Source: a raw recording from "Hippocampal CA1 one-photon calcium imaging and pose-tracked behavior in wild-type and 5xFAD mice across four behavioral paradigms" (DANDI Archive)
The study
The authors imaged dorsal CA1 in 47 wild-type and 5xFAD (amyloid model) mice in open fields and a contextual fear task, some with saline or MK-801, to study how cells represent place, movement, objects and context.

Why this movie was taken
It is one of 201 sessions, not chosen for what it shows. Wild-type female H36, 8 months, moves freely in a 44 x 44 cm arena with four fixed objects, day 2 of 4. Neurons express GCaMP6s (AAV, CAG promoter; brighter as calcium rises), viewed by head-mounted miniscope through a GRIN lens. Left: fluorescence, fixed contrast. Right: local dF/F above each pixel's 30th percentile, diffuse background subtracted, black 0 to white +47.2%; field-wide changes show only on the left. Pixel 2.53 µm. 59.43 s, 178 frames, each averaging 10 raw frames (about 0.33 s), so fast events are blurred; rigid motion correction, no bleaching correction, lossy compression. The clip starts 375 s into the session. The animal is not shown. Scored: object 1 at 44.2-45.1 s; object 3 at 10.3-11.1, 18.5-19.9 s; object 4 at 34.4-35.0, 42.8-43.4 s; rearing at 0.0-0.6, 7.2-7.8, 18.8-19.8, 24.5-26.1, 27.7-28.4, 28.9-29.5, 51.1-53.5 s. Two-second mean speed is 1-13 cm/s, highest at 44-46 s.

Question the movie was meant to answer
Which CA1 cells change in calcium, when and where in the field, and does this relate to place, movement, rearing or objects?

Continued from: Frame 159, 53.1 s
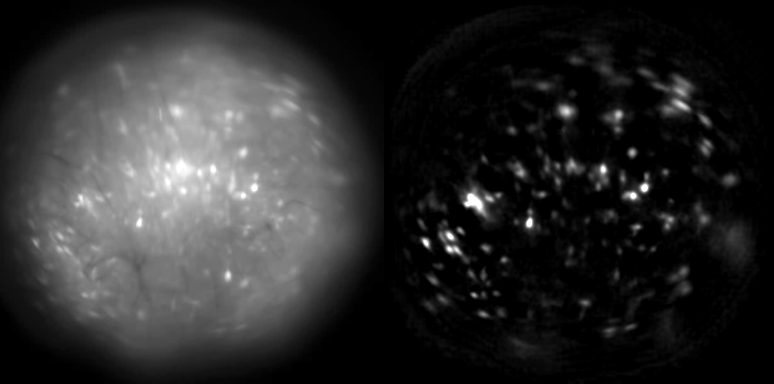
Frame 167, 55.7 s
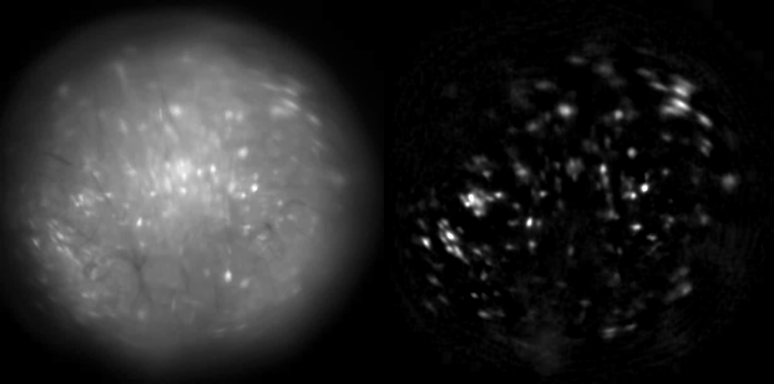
The CA1 cells recruited during the long rear begin to decline when it ends, at different rates. The irregular patch left of centre peaks near 90% above baseline at 53.4-53.7 s, just as rearing ends (53.5 s), and falls from then on; the display limit hides this for about a second. It halves in about two seconds and separates into several spots by 55.7 s. This supports a group of touching neighbours whose firing slows as calcium clears. The compact cell to its lower right stays high for another second, then fades more gradually. In the pair right of centre, the left member drops sooner, so their signals are partly separate. Firing that simply stopped with the posture, plus GCaMP6s decay, could explain the patch, but the mouse also moves faster from 54 s, so leaving a location could too. Field-wide glow drops by 4% in one frame as the rear ends, too little to account for the cells.

One cell below that pair strengthens only between 53.4 and 54.4 s, after the rear, then weakens; position or movement is likelier than rearing.

Beneath the central cell, a thin process appears from 54.7 s and strengthens by 55.7 s while the soma-like spot dims. It is still faint; it could be an active dendrite, or a slight focus shift may have exposed it.

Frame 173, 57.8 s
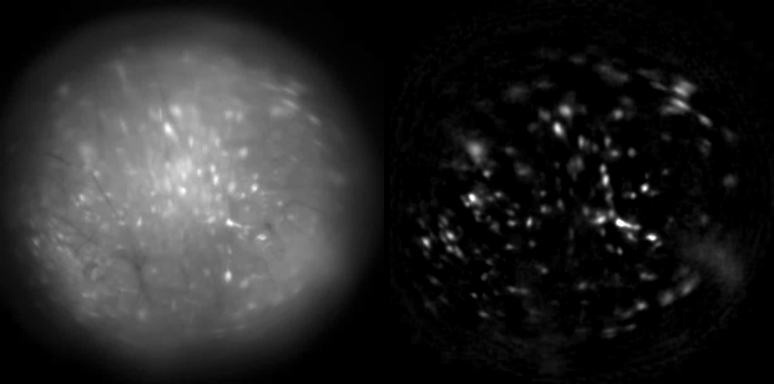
A branched process near the centre now becomes the strongest new signal in CA1, while the cells recruited during the long rear keep fading. A bead on the thin process beneath the central cell, doubtful at 55.7 s, rises first, from 55.7 s. The right-hand and left-hand branches then both start together, within one frame at about 56.4 s, and strengthen to 57.8 s; the right branch is bright in raw fluorescence too. Many nearby cells hold position, so calcium entry is more likely than a focus shift alone. It could be the dendrites of one neuron, possibly an interneuron, given the CAG promoter, but the lower stem that would join the bead to the branches barely brightens, so overlapping processes of several cells are possible. Each part takes over a second to rise, which fits repeated firing or a slow calcium signal, including glial, better than one back-propagating spike.

Separately, an upper, elongated cell left of centre brightens from 56.7 s, a hazy upper-left patch grows from 56.4 s, and a compact cell beyond the right branch is strong by 57.8 s; that last cell was also active in the right-sided group at 13-17 s. No rear or object visit is scored, so none of these needs one.

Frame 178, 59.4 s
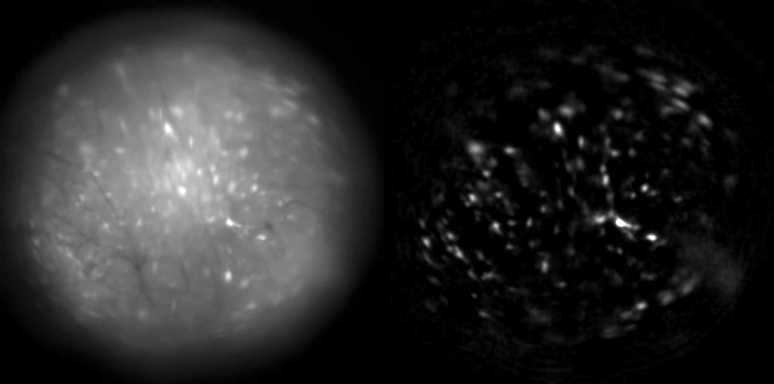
The branched central process keeps its calcium high to the end of the clip, while activity elsewhere in CA1 turns over slowly. Its right branch stays very bright from 57.8 to 59.4 s, in raw fluorescence too, although it may exceed the display limit. The upper stem dims slightly and the left branch remains moderate. Lasting this long argues against one brief spike and fits repeated firing or a slow local calcium signal. The uneven brightness could reflect dendritic compartments of one cell or overlapping processes, and a glial source remains possible.

The upper, elongated cell left of centre and the compact cell beyond the right branch also stay active, while the bright left-side cell fades. Next to the hazy upper-left patch, a small cell strengthens between 58.1 and 58.8 s, and a lower one becomes distinct by 59.1 s. No rear or object visit is scored, so position or movement remains a plausible drive, but a single minute without the animal's path cannot establish place coding.

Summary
Dorsal CA1 neurons fire sparsely. In other work, place cells burst in particular locations; here, GCaMP6s turns the calcium from such firing into fluorescence that outlasts the spikes, typically halving in 2-5 s. Over this minute, small, changing sets of cells took turns. Usually about 5-8% of some 260 sources were more than 20% above baseline, rising to about 12% at 53.7 s. About 20 cells rose together in the first second; new sets followed at 4-7 s, then a quieter spell at 10-12 s, and staggered right-sided recruitment at 12-17.5 s as the mouse stopped. Different cells followed around the rears at 24-30 s and the object 4 visits at 34 and 43 s. Many weak cells joined during runs near 22 s and 44-45 s. A left-side group was active at 46-52 s. The largest joint recruitment came during the long rear (52-53 s) and declined as it ended. A branched central process then stayed active to 59.4 s. Signals of neighbours were weakly correlated within about 50 µm and uncorrelated beyond, indicating mostly individual activity.

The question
Partly answered. The movie shows which cells change, when and where: for example, the right-sided group (12-17.5 s), lower-left cells (33-35.6 s), left cluster (46.3-52 s) and branched process (56-59.4 s). Several responses began before the scored event: the 6.4 s group, the central cell at 17.1 s, the strong cell at 22.8 s, and lower-left cells by 34.2 s. Contact or rearing therefore did not start them, although approach could have. The best rear-related candidates are the cells rising at 52.0-53.1 s and the lower pair that stepped up in both rears at 27.7-29.5 s. No cell followed rears consistently, and without the first and long rears the population showed no clear link to rearing. Running did not reliably recruit strong cells. Position is known only as centre, wall or corner, so place coding cannot be tested; one right-side cell was active both in the centre (12.8 s) and in a corner (57.4 s).

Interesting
1. The branched process at 56-59.4 s adjoins the spot with extensions at 33.2 s, which lies at the same place as the 28 s crescent, but the bright parts differ. It could be one neuron with prolonged dendritic calcium. Confidence is low on shared source and cell type; glia or overlapping processes remain possible. Two-photon imaging with a cell-type-specific marker could test this.

2. Two left-side groups, at 3.7-9 s and 46-52 s, look alike but are about 70 µm apart and never active together. In the second, separate cells joined a diffuse glow. Whether place cells cluster locally is disputed: a two-photon study found none (PMC12933062). Viral GCaMP can also cause slow abnormal calcium waves in hippocampus, 200-300 µm wide and travelling (PMC11265795); this group is smaller and shows no clear travel. Confidence is high that the groups differ, low on cause. Demixing cells across the session and aligning them with position would test it.

3. A lower-field cell right of centre is bright in raw fluorescence at 0, 17.5, 33.2, 48.3 and 59.4 s but changes little in dF/F. It could be overexpressing GCaMP, have high resting calcium or fire steadily. Confidence is high for the pattern, low for the reason. Ratiometric calcium imaging and histology for nuclear filling could distinguish these.

